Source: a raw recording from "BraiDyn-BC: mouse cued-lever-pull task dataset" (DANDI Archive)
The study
The database links wide-field calcium imaging of mouse neocortex to behaviour while 25 water-restricted, head-fixed mice learn, over 15 sessions, to pull a lever with the right forelimb within 1 s of a tone and hold it for water.

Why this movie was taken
It is one excerpt of many, not chosen for its content: training day 3, male VGluT1-Cre::Ai162 mouse, 113 days old, awake. GCaMP6s in excitatory neurons reports population calcium, not single cells. Dorsal cortex through intact skull; olfactory bulbs top, visual cortex bottom, left hemisphere left. Left panel: blue-excited fluorescence, fixed contrast. Right panel: blue minus violet dF/F against each pixel's 25th percentile in the clip, -4.3% (black) to +17.1% (white); some blood-flow signal may remain on vessels. 0-59.4 s, 199 frames, each averaging 9 raw frames (about 0.3 s), so faster events blur. No spatial scale. Tones: 3.9 and 43.7 s (successful pulls; water 4.2, 44.0 s), 50.5 s (pull too short), 27.7, 33.0, 38.4 s (missed). Other pulls occur without a tone, mostly 7-23 s; licks are also logged, including after missed tones.

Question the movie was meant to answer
How does activity across dorsal cortex vary over time and between regions, and does it relate to tones, pulls, licking, water or body movement?

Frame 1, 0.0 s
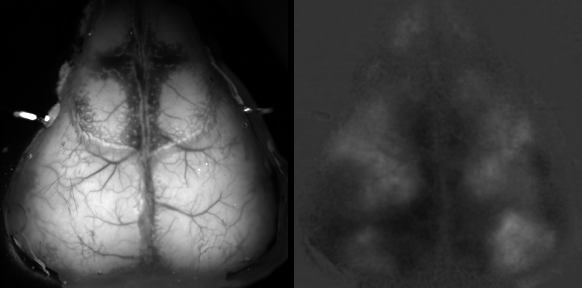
The system is the dorsal cortex of an awake mouse, both hemispheres seen through intact skull: motor areas in front, somatosensory cortex in the middle and to the sides, retrosplenial cortex along the midline, visual cortex at the back. When excitatory neurons spike, calcium enters and GCaMP6s brightens. Each pixel pools many cell bodies, dendrites and axons, and the indicator's slow decay outlasts the spiking by up to a second or so. These areas are linked by long-range, callosal and thalamic connections, so activity normally shifts even without a stimulus. The experiment asks how tones, forelimb pulls, licking and water add to that ongoing activity in an animal still learning on day 3.

Now, about 4 s before the first tone, the cortex is in a low, patchy state rather than silent. The strongest signal is in right posterior-lateral cortex, probably visual, with only a weak counterpart on the left. Paired, weaker patches lie over the central somatosensory region, probably limb and trunk areas, while midline retrosplenial cortex sits slightly below its own baseline. The near-symmetry of the central patches fits shared callosal or thalamic drive, or small body movements. The one-sided posterior patch could reflect spontaneous or visual input; a single frame cannot decide.

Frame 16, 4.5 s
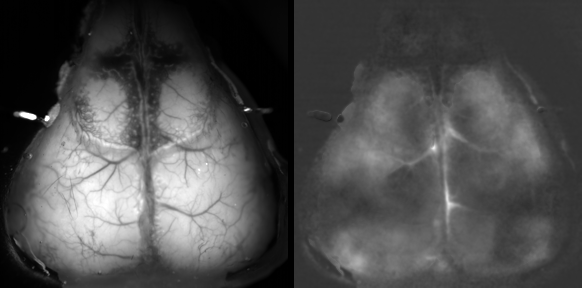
Dorsal cortex switches from a pre-tone trough in central cortex to broad, bilateral activation as the mouse pulls the lever and licks. Visual areas brighten on both sides at 0.6 s, fade by 1.5 s and brighten again from 2.1 to 3.0 s, before any tone. The early right-sided patch was therefore part of a bilateral fluctuation rather than a lasting asymmetry.

Meanwhile, central cortex, probably limb and trunk somatosensory areas, dips at 1.2 s, partly recovers at 1.5 s, then sinks to a symmetric low at the display floor, so its true depth is hidden. Frontolateral patches rise from 3.0 s. The load sensor is below average before the tone (0.6 at 2-4 s), which fits stillness and little body feedback, though an internal state change remains possible.

Pull and licking are both logged from 4.1 s, 0.2 s after the tone. By 4.2 s frontal, lateral somatosensory and left visual cortex have jumped, too early for water at 4.2 s to explain all of it. At 4.5 s the centre is just above baseline but still below its surroundings. A right-forelimb pull alone should favour the left, so licking, posture or arousal probably contribute. The sharp midline sinus and vein signal is probably residual blood-flow or motion signal, not spiking.

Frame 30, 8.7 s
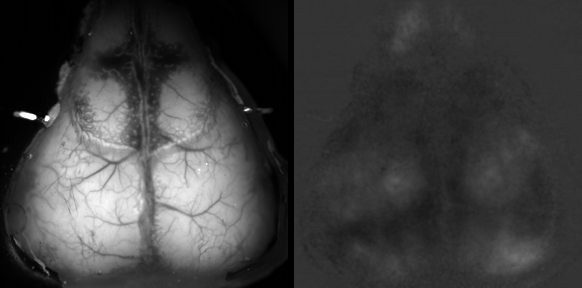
The activation around the rewarded pull moves backward and medially through dorsal cortex, then collapses after the lever is released. Frontal motor and lateral somatosensory areas lead. Central patches, probably limb and trunk somatosensory cortex, climb in both hemispheres to a peak at 6.0-6.6 s, as licking (4.1-6.0 s) and the held pull (4.1-6.7 s) end. This order would fit sensory feedback from licking, holding and posture following movement onset, but that is a guess.

Frontal cortex fades first, with a brief lateral rebound near 7.2 s, around a short second pull (7.3-7.6 s). By 8.1 s activity is confined mainly to the central patches, and by 8.7 s only faint cores remain, with most cortex near or below its baseline. The loss over about 2 s partly reflects GCaMP6s decay.

Visual cortex behaves separately: the left flares at 5.1 s and is low by 6.6 s, while the right is raised at 8.1-8.7 s. The olfactory bulbs rise as cortex falls, peaking near 8.1 s, perhaps with sniffing. The midline vessel signal dips and returns within about 1.5 s before vanishing, largely while the lever is held, which suggests movement or venous pressure rather than spiking.

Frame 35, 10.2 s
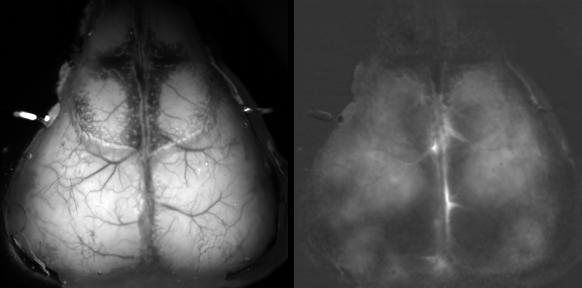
Dorsal cortex activates broadly again, this time around a self-initiated pull and licking, with no tone or water. It first sinks further, with frontolateral cortex lowest at 9.3 s. The paired central patches, probably limb and trunk somatosensory cortex, then rise together by 9.6 s while most of frontal cortex is still low. By 9.9-10.2 s frontal motor and lateral somatosensory areas have joined in both hemispheres, reversing the front-to-back order seen after the rewarded pull.

The log fits this order: a brief untoned pull at 9.4-9.6 s precedes the central rise, and licking from 9.9 s coincides with the spread to frontal and lateral cortex. Limb and trunk feedback could therefore recruit the centre first and licking the rest, although wider body movement may drive both. The abrupt midline vessel signal starts with the licking, and with relief at the skull edges it supports movement, so small brightness changes there are not spiking. Neither tone nor reward is needed for such a state.

Cortex between the central and visual patches stays low, and the olfactory bulb signal is gone by 9.3 s.

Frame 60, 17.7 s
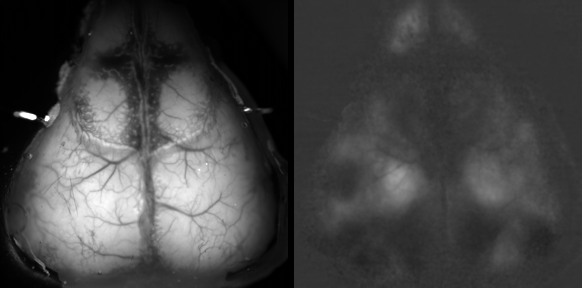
Dorsal cortex carries the wave under way at 10.2 s to a peak, lets it retreat slowly, then mounts a second, weaker one, both during logged untoned pulls and without tone or water. There is no retreat between 10.2 and 11.4 s: frontal motor, somatosensory and visual areas keep rising in both hemispheres through the pull at 10.3-11.4 s. A bright focus in left anterolateral somatosensory cortex peaks at 11.1-11.7 s, as expected from right-forelimb feedback, though the right side is nearly as active.

Frontal cortex falls by 12.6 s, leaving small paired medial patches, while the central limb and trunk patches stay high through 13.8 s, somewhat stronger on the right at 12-13 s. Further brief pulls (12.4-12.7, 13.4-13.7 s) and raised body load make continuing input more likely than GCaMP6s decay alone. The second broad activation at 16.5 s accompanies a pull (16.0-16.8 s), brief licking and the midline vessel signal. By 17.7 s it has shrunk to central cores, stronger on the left as another pull begins.

Right lateral visual cortex drops below baseline by 12.6 s and is lowest near 15.0 s. The olfactory bulbs, mainly the left, stay raised from 11.4 s through both cortical highs and lows, so opposition between bulb and cortex does not hold generally.

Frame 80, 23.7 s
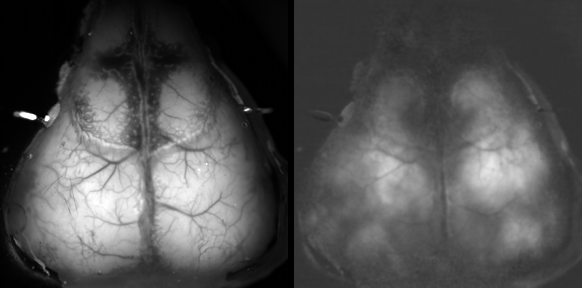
Dorsal cortex passes from a central pattern to a frontolateral-visual one and back, with no tone or water. The central patches, probably limb and trunk somatosensory cortex, hold through 18.6 s and are near baseline by 19.8 s, as if movement feedback had stopped; the load sensor agrees, falling to 0.7 and then 0.4 of average at 18-22 s. Visual cortex then rises on both sides, left first, followed by frontal motor and lateral somatosensory areas. By 21.6 s frontal cortex reaches about 9-11%, stronger than after the first reward, with no logged pull or lick, while the central patches lie at baseline. This resembles the state before the first tone, but that central trough was far deeper. Whisking, facial movement or an internal state shift are possible.

By 22.8 s frontal and visual signals have faded and right lateral somatosensory cortex lingers. An untoned pull (22.8-23.2 s) and licking (from 23.1 s) begin, the midline vessel signal returns, and by 23.7 s the central patches have surged, with right frontal cortex high too. The stronger right side argues against right-forelimb feedback alone and fits licking or wider body movement.

The olfactory bulbs fall below baseline by 18.6 s and largely recover by 22.8 s.

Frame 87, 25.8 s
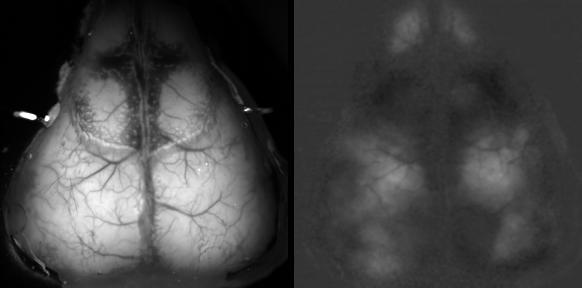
Dorsal cortex carries the untoned surge to a peak, then shuts down from front to back. The central patches, probably limb and trunk somatosensory cortex, climb until 24.3-24.9 s, after the logged pull (to 23.2 s) and licking (to 23.8 s) have ended but while body load is still raised. The right core exceeds the display limit, so its true peak is hidden. The right leads through 24.6 s, again favouring posture or movement of other limbs over right-forelimb feedback alone; by 25.2 s the two sides are equal.

Frontal motor cortex is already weakening by 24.6 s while the central patches are near maximum, and frontolateral areas fall below baseline by 25.5-25.8 s. This repeats the order seen after the rewarded pull, so reward is not needed for it. Movement drive may end before body feedback does, although the central patches also start their decay from a higher level.

Visual cortex peaks near 24.0 s on the right, while the left peaks about 0.6 s later. The olfactory bulbs rise together from 24.3 s, when the central patches are near their peak, and stay raised as cortex falls, perhaps reflecting sniffing. All this precedes the 27.7 s tone.

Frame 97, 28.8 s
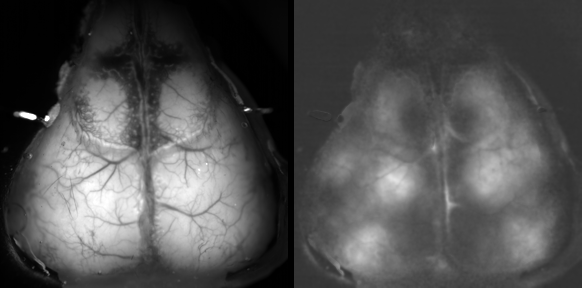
Dorsal cortex goes quiet, then activates broadly in both hemispheres after the 27.7 s tone, which the mouse misses. The earlier wave drains until, at 27.0-27.3 s, most areas sit near or below baseline. Left visual cortex already begins to recover at 27.3 s, and both visual areas and a small left central patch are raised in the interval containing the tone, so the tone may not have started them. Frontal motor and lateral somatosensory cortex rise only by 28.2 s, and both central patches, probably limb and trunk somatosensory cortex, are strong by 28.8 s, while medial frontal and retrosplenial cortex stay comparatively low.

No pull is logged, but the mouse licks from 27.9 to 28.9 s and body load doubles the session average, so a lever pull and water are unnecessary for a response like that at 4.5 s. Licking, wider movement or tone-triggered arousal could drive it, and the returning midline vessel signal supports movement. In other mice, sounds activate visual cortex largely through the small movements they evoke (PMC9905016).

The olfactory bulbs lose their signal by 26.4 s and dip below baseline. A fall that fast suggests blood flow or motion may contribute beyond GCaMP6s decay.

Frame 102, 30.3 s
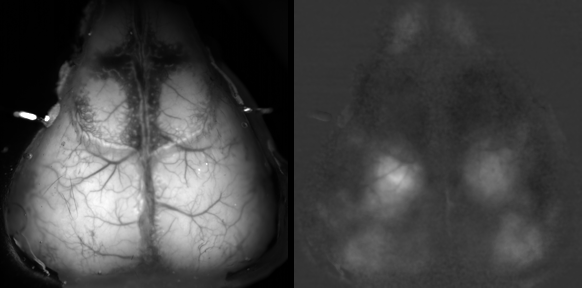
Dorsal cortex finishes the response to the missed tone with the same front-to-back shutdown seen after the rewarded pull and the untoned surge, so this order depends on neither water nor a completed trial. Activity stays broad through 29.4 s, about 0.5 s beyond the last lick. Frontal motor and lateral somatosensory cortex then weaken and are near or below baseline by 30.0-30.3 s, while the central patches, probably limb and trunk somatosensory cortex, persist. Body load is high until about 30 s, so continuing feedback could sustain them up to then, though they also decay from a higher level. The steep frontal fall is quick for GCaMP6s decay alone, so blood-flow or motion signal may contribute.

The left central patch now outlasts the right, the reverse of 24 s. No lever pull is logged here, so left dominance does not require one; other limbs, posture or a forelimb movement that missed the lever may be involved. Visual cortex fades on both sides.

The olfactory bulbs rise together from 29.1 s, peak around 29.4-29.7 s and fade by 30.3 s. As at 24.3 s, they rise when the central patches are near maximum, consistent with sniffing linked to movement or arousal.

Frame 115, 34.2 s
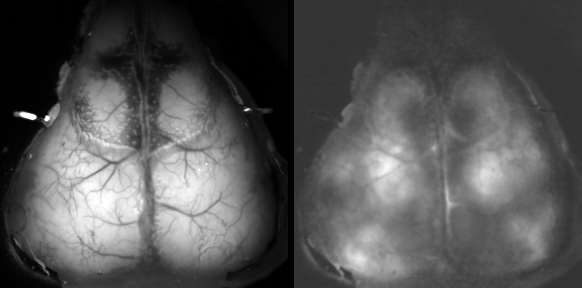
Dorsal cortex drains most of the previous wave, then rebuilds through visual, frontal and finally central areas, as it did from 19.8 to 23.7 s without a tone. The right central patch fades to about 2-3% by 31.5 s, but a small left central core, probably limb or trunk somatosensory cortex, stays near 4-5% throughout, although body load is almost nil at 30-32 s. Visual cortex activates broadly on both sides at 31.5 s. Lateral somatosensory cortex is then lowest. By 32.4 s visual activity has waned and frontal motor cortex is raised in both hemispheres, before the 33.0 s tone, so the tone cannot have started that rise.

After this second missed tone, licking is logged at 33.3-34.1 s without a pull. Activity is broad by 33.6 s, and both central patches and left visual cortex are strong by 34.2 s. Frontal cortex gains little beyond its pre-tone level, so the added response is mainly somatosensory and visual. Its delay of about 1.2 s resembles that after the 27.7 s tone and fits licking, tone-evoked arousal or other movement. The midline vessel signal again appears with the licking. The left central patch is brightest anterolaterally, here without a recorded pull.

The olfactory bulbs stay below baseline from 30.9 to 33.0 s and recover as cortex activates.

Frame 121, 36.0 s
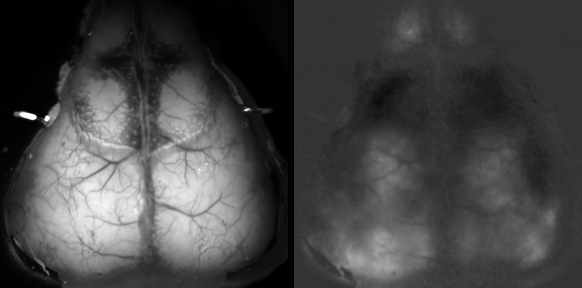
Dorsal cortex shuts down from front to back again after the second missed tone, so this order now follows the rewarded pull, an untoned surge and both misses. Activity is broad at 34.5 s, after licking has ended but with body load still raised. Frontal motor cortex fades by 35.1 s and falls below baseline by 35.4-36.0 s, while right lateral somatosensory cortex drops by 35.7 s. The central patches decline more slowly, and on the left the anterolateral part gives way to a more even patch extending backward and medially by 35.1 s. That may mean changing limb or trunk feedback, or simply unequal decay.

Unlike after the first miss, visual cortex remains among the strongest areas at 36.0 s, spreading medially on the left and flaring along its lateral edge on the right. Ongoing visual or arousal-related drive could sustain it separately from body feedback.

The olfactory bulbs rise together from 34.5 s and are strongest around 35.1-35.4 s, about 2 s after licking began, the same delay as after the first miss. Sniffing is plausible, but the untoned rise at 24.3 s shows that no tone is required.

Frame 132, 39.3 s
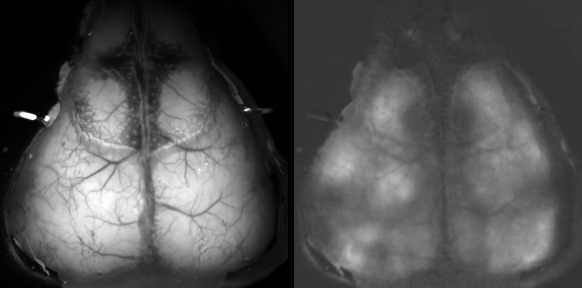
Dorsal cortex separates into active visual areas and a low centre, then activates broadly after the third missed tone at 38.4 s. Visual cortex strengthens on both sides by 36.6 s while the central patches fade. It therefore has drive of its own, perhaps visual input or arousal, and is not just a remnant of the last wave. The central patches, probably limb and trunk somatosensory cortex, sink below baseline by 37.2 s and are lowest near 37.8 s, more so on the left, as expected if body feedback had stopped; body load is only 0.3 of average at 36-38 s.

The right visual area and the centre start upward slightly at 38.1 s, before the tone. Frontal motor cortex stays near baseline until it, unlike before the 33.0 s tone, so the frontal rise is better evidence for an event at the tone. Licking begins at 38.6 s, however, and frontal cortex has risen by 38.7 s, so tone and licking cannot be told apart. The bright midline sinus and its branches at 38.7 s show that motion or blood flow contributes. By 39.3 s, with that signal reduced, frontal motor, lateral somatosensory and left central cortex are clearly active, while medial frontal cortex lags. The left centre leads although no pull is logged.

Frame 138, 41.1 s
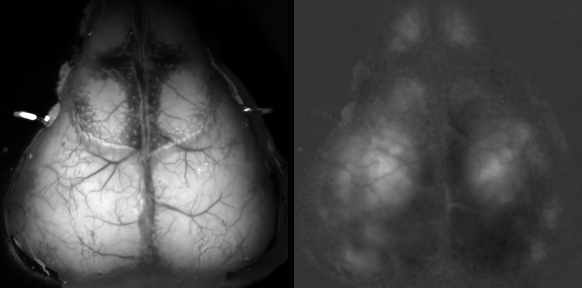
Dorsal cortex peaks about 1.2-1.5 s after the third missed tone, as licking (38.6-39.6 s) ends, then contracts onto the central limb and trunk patches. A focus in left lateral somatosensory cortex, probably whisker or face area, flares to about 13% at 39.6-39.9 s and falls to half by 40.5 s. Brief right-sided whisker or facial input could explain it, without a matching focus on the right. The right central patch, initially behind the left, strengthens by 39.9-40.2 s, which argues against right-forelimb feedback alone, as does the absence of a logged pull; bilateral orofacial or postural movement fits better.

Frontal motor cortex fades from 40.2 s, faster on the right, while both central patches persist at 41.1 s. Right medial visual cortex falls alongside it and ends below baseline, with only weak left and lateral visual foci remaining. "Front-to-back shutdown" was therefore too simple: the centre outlasts its surroundings, while visual cortex varies independently.

The olfactory bulbs rise clearly by 39.9 s and stay raised at 41.1 s, the third such rise after a missed tone, consistent with sniffing linked to movement or arousal.

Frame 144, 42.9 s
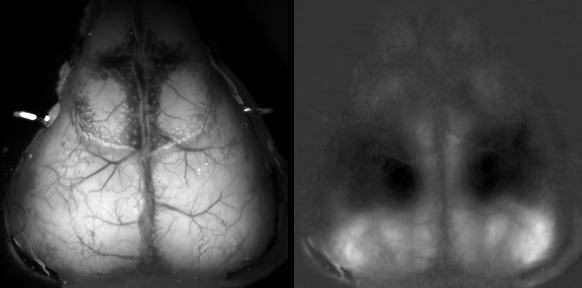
Dorsal cortex swings from central to posterior-medial activity, completing the switch before the 43.7 s tone. The central patches, probably limb and trunk somatosensory cortex, collapse by 41.7 s, and by 42.6-42.9 s they form deep paired troughs. As before 38.4 s, this fits body feedback stopping; it means low activity relative to baseline, not proof of active inhibition.

Visual cortex fires in two separate episodes. Its lateral parts flare on both sides at 41.4-41.7 s, then fade, and parts of it, especially on the right, fall below baseline by 42.6 s. Within one frame, at 42.9 s, nearly all visual cortex lights up bilaterally, joined by retrosplenial and medial frontal strips flanking a darker sinus, which argues against a vessel artefact. Other mouse work shows these areas linked and often co-active, so a shared arousal shift or a visual input, such as from eye movement, could drive it.

Left lateral somatosensory cortex lingers until about 42.3 s, while the olfactory bulbs fade by 42.0 s.

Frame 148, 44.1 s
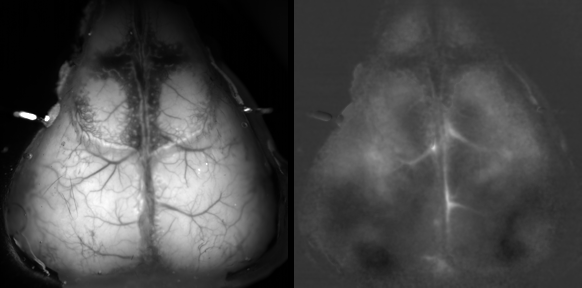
Dorsal cortex leaves its posterior-medial state and begins the second rewarded response, with frontal motor and lateral somatosensory areas rising in both hemispheres by 44.1 s, as at 4.5 s. The visual burst collapses first: its middle portions darken by 43.2 s, leaving medial and lateral bands, and patches sit below baseline by 43.5 s. That drop precedes the 43.7 s tone and is fast for GCaMP6s decay alone, so a non-calcium contribution is possible.

The central troughs are already shallower at 43.5 s, so the tone may not have started their recovery, although averaging blurs this timing. The left centre is still low at 43.8 s and fills by 44.1 s, alongside a focus in left anterolateral somatosensory cortex, stronger than its right counterpart. Right-forelimb pull feedback is plausible, but bilateral activation again implies licking, posture or arousal too. Water at 44.0 s is too late to explain the onset. Midline vessels brighten, consistent with movement.

The olfactory bulbs, mainly the left, rise before the tone, unlike their later rises after misses.

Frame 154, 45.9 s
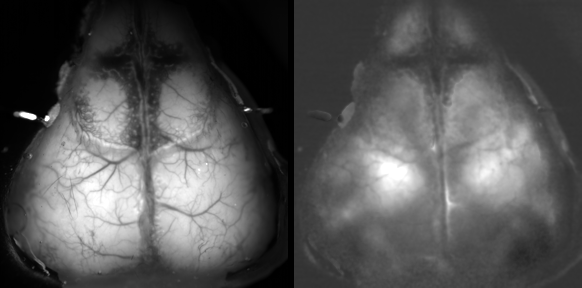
The second rewarded response unfolds in two phases, with frontolateral cortex leading and the central limb and trunk patches taking over, at about the same delay after the tone as in the first rewarded trial. At 44.4-44.7 s, during the first pull and licking (43.9 to about 45 s), frontal motor and lateral somatosensory areas are raised on both sides while medial frontal cortex lags. Activity in left somatosensory cortex expands from its anterolateral focus backward and medially, ahead of the right, which fits right-forelimb pull feedback followed by wider limb or trunk feedback.

Frontal cortex eases at 45.0-45.3 s, then strengthens again, now including medial parts, as both central patches surge and the left reaches the display limit by 45.9 s. The midline vessel signal rises again with a second logged pull that starts at 45.6 s, after lick contacts have stopped. Renewed lever or body movement therefore explains this phase better than licking, although similar surges occur without reward.

Visual cortex stays low, deepest on the right at 44.4-44.7 s. The olfactory bulbs fade by 44.7 s and rise strongly by 45.6-45.9 s, about 2 s after the tone, as after misses, perhaps with sniffing.

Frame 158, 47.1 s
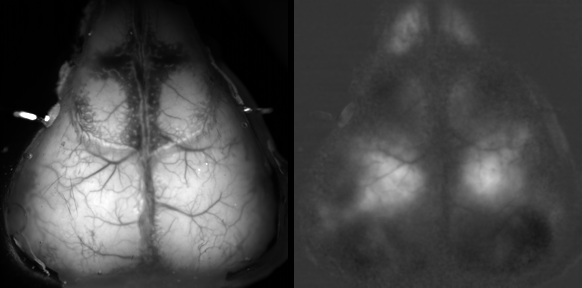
The second rewarded response peaks in the left central patch, probably limb and trunk somatosensory cortex, then contracts onto both central patches as its surroundings shut down. The left patch is broadest at 46.2 s, about 2.2 s after water and as the second pull ends (46.3 s), and it exceeds the display limit from 45.9 to 46.5 s. The right peaks at nearly the same time, at about 16%, and the two sides decline together, matched by 46.8-47.1 s. An early left bias followed by equalisation fits right-forelimb feedback giving way to bilateral posture or limb input; no lick contact is logged after 45.0 s. The clipped left peak limits this comparison.

Frontal cortex fades progressively, and its lateral parts are at or just below baseline by 47.1 s, as in earlier rewarded, missed and untoned bouts. Visual cortex sinks on both sides, deepest laterally on the right, unlike its persistence after the second miss.

Vessels crossing the central patches darken relative to their surroundings from about 46.2-46.5 s. Blood flow increasing after local activity could explain this, making some of the apparent decay non-neuronal. The olfactory bulbs stay raised, especially the left, as cortex falls.

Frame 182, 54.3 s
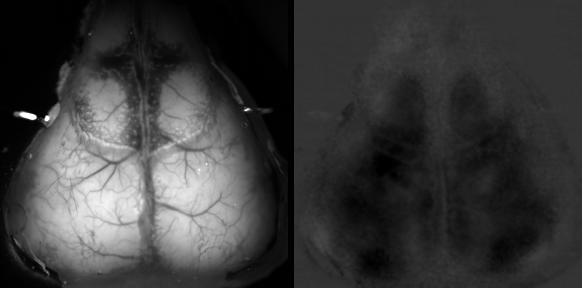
Dorsal cortex drains after the second reward, then mounts another broad bilateral response after the 50.5 s tone, with licking (50.7-51.8 s) and a pull (50.9-52.5 s) that earns no water. The central limb and trunk patches shrink to faint cores by 49.5 s and sink to paired troughs of about -2 to -3% by 50.1-50.4 s, before the tone. Lateral visual cortex rises separately, first on the right and then on both sides.

At 50.7 s the central patches have begun to recover, and retrosplenial and adjacent medial cortex are raised. This resembles 42.9 s, though the midline vessels, bright as licking starts, make motion or blood flow a likely contributor here.

By 51.9 s frontal motor, somatosensory and visual areas are active, with medial frontal cortex lagging. The right central patch is the stronger, so a right-forelimb pull need not produce left dominance; posture or licking probably adds. Frontal cortex fades first again, and the olfactory bulbs peak at 53.1 s.

By 54.3 s nearly all cortex is well below baseline. A fall this deep within 1.2 s probably combines reduced spiking with residual blood-flow signal, since GCaMP6s decays slowly.

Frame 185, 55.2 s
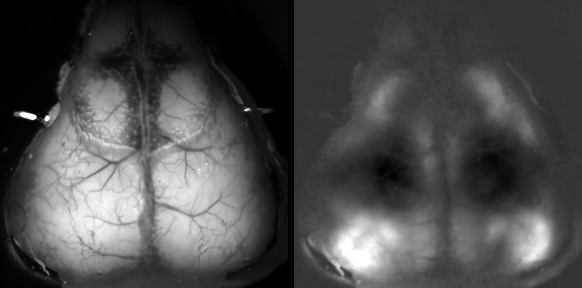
Dorsal cortex leaves its global low by re-entering the state in which frontolateral and visual areas are active while the centre stays silent, with no tone, water, pull or lick and low body load (0.4 of average). Faint frontolateral foci appear on both sides by 54.6 s, slightly ahead of visual cortex, whereas visual cortex led at 19.8-21.6 s, so the order is not fixed. Lateral visual cortex joins by 54.9 s. By 55.2 s it has surged and spread medially, with the left reaching the display limit, and retrosplenial and adjacent medial cortex have risen beside a dark sinus, which argues against a vessel artefact.

A rise this fast suggests synchronous spiking, perhaps from an arousal shift, eye movement or whisking; a visual input is possible too. The central patches, probably limb and trunk somatosensory cortex, remain paired troughs, deeper than at 21.6 s, consistent with absent body feedback. Because they stay low as their surroundings recover, a uniform blood-flow change cannot explain them. The pattern recalls 42.9 s, but with stronger frontolateral activity. It follows the last tone by almost 5 s, so it is no direct response to one, but the imaging cannot show whether the mouse is expecting another.

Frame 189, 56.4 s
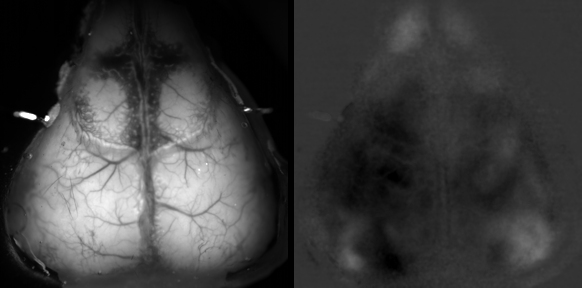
Dorsal cortex lets the frontolateral-visual state collapse without the central surge that followed it at 23.7 s, so one pattern does not oblige the next. Visual cortex weakens from 55.5 s and falls steeply on the left. By 56.1 s the left keeps only a weak lateral focus beside a posterior-medial trough, while right lateral visual cortex stays raised through 56.4 s. That late asymmetry suggests continuing one-sided visual drive, or simply unequal decay from a shared burst.

Frontolateral foci disperse by 55.8 s. The central limb and trunk troughs are deep until 55.5 s and largely fill by 55.8-56.1 s, when a single very brief pull is logged at 55.8 s. Short limb feedback is therefore a reasonable explanation, although the right centre rises above baseline while the left stays slightly below it. The left centre and surrounding somatosensory and motor cortex then sink again by 56.4 s, more than the right; residual blood-flow signal may contribute.

The olfactory bulbs rise by 56.1 s, left more than right, with the centre near baseline and no licking. Their rises therefore need neither strong central activity nor lick contact, but they may still follow movement through sniffing.

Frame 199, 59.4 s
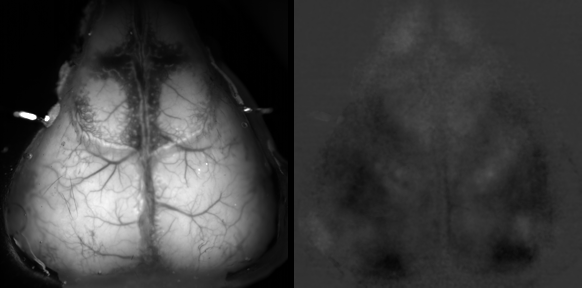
Dorsal cortex runs one last untoned cycle, from central trough to frontolateral-visual burst to weak central recovery. The central patches, probably limb and trunk somatosensory cortex, sink together to the display floor by 57.0-57.3 s, hiding their true depth, as expected if body feedback stopped; body load is 0.6 of average and no pull or lick is logged then. Visual cortex first activates as a rim around a quieter core, clearest on the left, perhaps because higher visual areas or parts of the retinotopic map differ in drive. By 57.6-57.9 s it surges bilaterally with frontolateral and retrosplenial cortex, flanking a dark sinus, while the centre stays silent.

By 58.5 s, as a short pull begins (58.5-59.0 s), the troughs have filled and activity is broad but moderate, higher on the right. The central patches reach only about 3-5% at 58.8 s, so this handover repeats that at 23.7 s far more weakly, here with a pull but no licking. By 59.4 s lateral somatosensory and posterior visual areas are below baseline.

Across the clip, broad somatosensory-motor waves accompany licking and pulling, whether or not a tone or water occurs, while frontolateral-visual bursts arise in the quieter gaps, making movement and arousal plausible shared drivers.

